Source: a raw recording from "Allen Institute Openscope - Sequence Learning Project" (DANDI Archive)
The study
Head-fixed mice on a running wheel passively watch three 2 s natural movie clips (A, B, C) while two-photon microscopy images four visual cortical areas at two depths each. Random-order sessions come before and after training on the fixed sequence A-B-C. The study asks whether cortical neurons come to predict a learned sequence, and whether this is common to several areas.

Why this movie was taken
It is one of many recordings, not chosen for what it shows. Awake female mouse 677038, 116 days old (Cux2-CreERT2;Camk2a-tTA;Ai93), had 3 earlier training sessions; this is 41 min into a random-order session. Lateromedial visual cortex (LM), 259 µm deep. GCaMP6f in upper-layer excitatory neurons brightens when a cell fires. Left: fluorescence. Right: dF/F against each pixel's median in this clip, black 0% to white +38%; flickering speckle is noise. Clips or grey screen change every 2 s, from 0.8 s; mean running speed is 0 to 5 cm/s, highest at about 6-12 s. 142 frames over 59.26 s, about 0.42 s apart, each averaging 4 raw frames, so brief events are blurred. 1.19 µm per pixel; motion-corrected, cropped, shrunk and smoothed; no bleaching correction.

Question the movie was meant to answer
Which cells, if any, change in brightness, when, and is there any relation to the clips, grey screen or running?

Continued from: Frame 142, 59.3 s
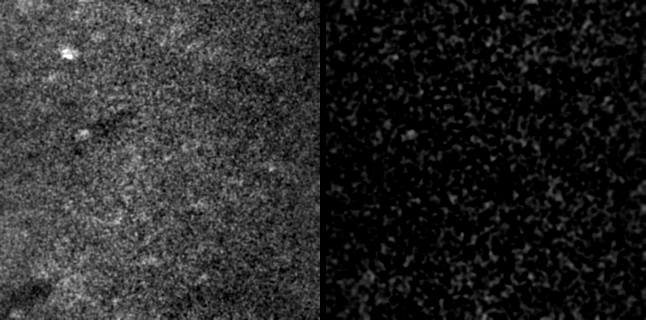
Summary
Upper-layer LM excitatory neurons combine visual, recurrent and state-related input. When they spike, calcium enters and brightens GCaMP6f, and the signal fades as calcium is cleared. Throughout the minute a few cells fired at a time while most stayed near baseline. A steadily bright neuron burst from 0.4 to 2.5 s, declining until about 5 s, as an off-centre cell joined at 4.2 s. Firing then moved through small sets until 16.4 s and was densest at about 6 to 12 s. A left-of-centre neuron was the main repeat participant, bursting at 4.2 (weakly), 5.5, 11.8, 13.4, 16.4, 22.3, 37.4, 39.9 and 42.4 s. Another neuron fired at 17.7, 19.8, 31.9 and 33.6 s. Activity nearly ceased at about 24 to 31 s. Later came the off-centre cell at 44.6 s, a strip-side cell at 50.4 to 52.1 s, a right-of-centre cell at 52.5 s and the bright neuron's neighbour at 57.6 s; nearly all were quiet by 59.3 s. The field-wide brightness changes are mostly stray screen light: they follow each clip, are flat in grey screen, and appear almost equally inside blood vessels.

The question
Some cells are related to the clips. The repeat participant fired 0.6 to 1.1 s into clip C in five of eight presentations and 1.4 to 1.6 s into clip B in four of seven, and no burst began in eight A clips or six complete grey screens; shuffling the clip labels matches this pattern in fewer than 1 in 10,000 cases. A neuron left of and below centre fired 0.7 to 1.1 s into clip A in five of eight, faintly in one of them, and once in B (shuffle p about 0.002, so weaker evidence given the many cells examined). No cell fired at every onset, and most fired too rarely to test. Late-B firing cannot be read as predicting C: it also came when A or B followed, and a late feature of B explains it as well. Bursts before, during and after the fastest running show that running is not required. Yet about four detectable cells were active per frame at 6 to 12 s, against two or fewer in most later periods, and the grey screen then (6.8 to 8.8 s) was far more active than the later ones. One running episode, with activity already raised before it, cannot separate running from other causes; in other work LM cells show diverse tuning to running [PMC8967903].

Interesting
1. The repeat participant's two preferred moments, one in B and one in C, could share an image feature. A cell at the matching position three days earlier fired in clip B in five of nine presentations, at about 0.4 to 1.2 s, and in none of five C clips, so its tuning may shift or be unreliable. I am confident of the clip relation in this minute, less so of the day-to-day change. Aligning its activity to the clips over all sessions would test it.

2. One neuron kept a high baseline between bursts, and a bright cell sits at the matching position three and seven days earlier. High GCaMP expression or lastingly raised resting calcium fits better than acute poor health, but its cause is a guess. Calcium-independent excitation near the isosbestic wavelength and post-hoc staining could separate these.

3. Four neurons below the centre fired together at 8.4 s in a grey screen, while the mouse ran. The group is clear; a response to the end of clip C, running or spontaneous activity could explain it. Comparing grey screens with and without running over the session would separate these.

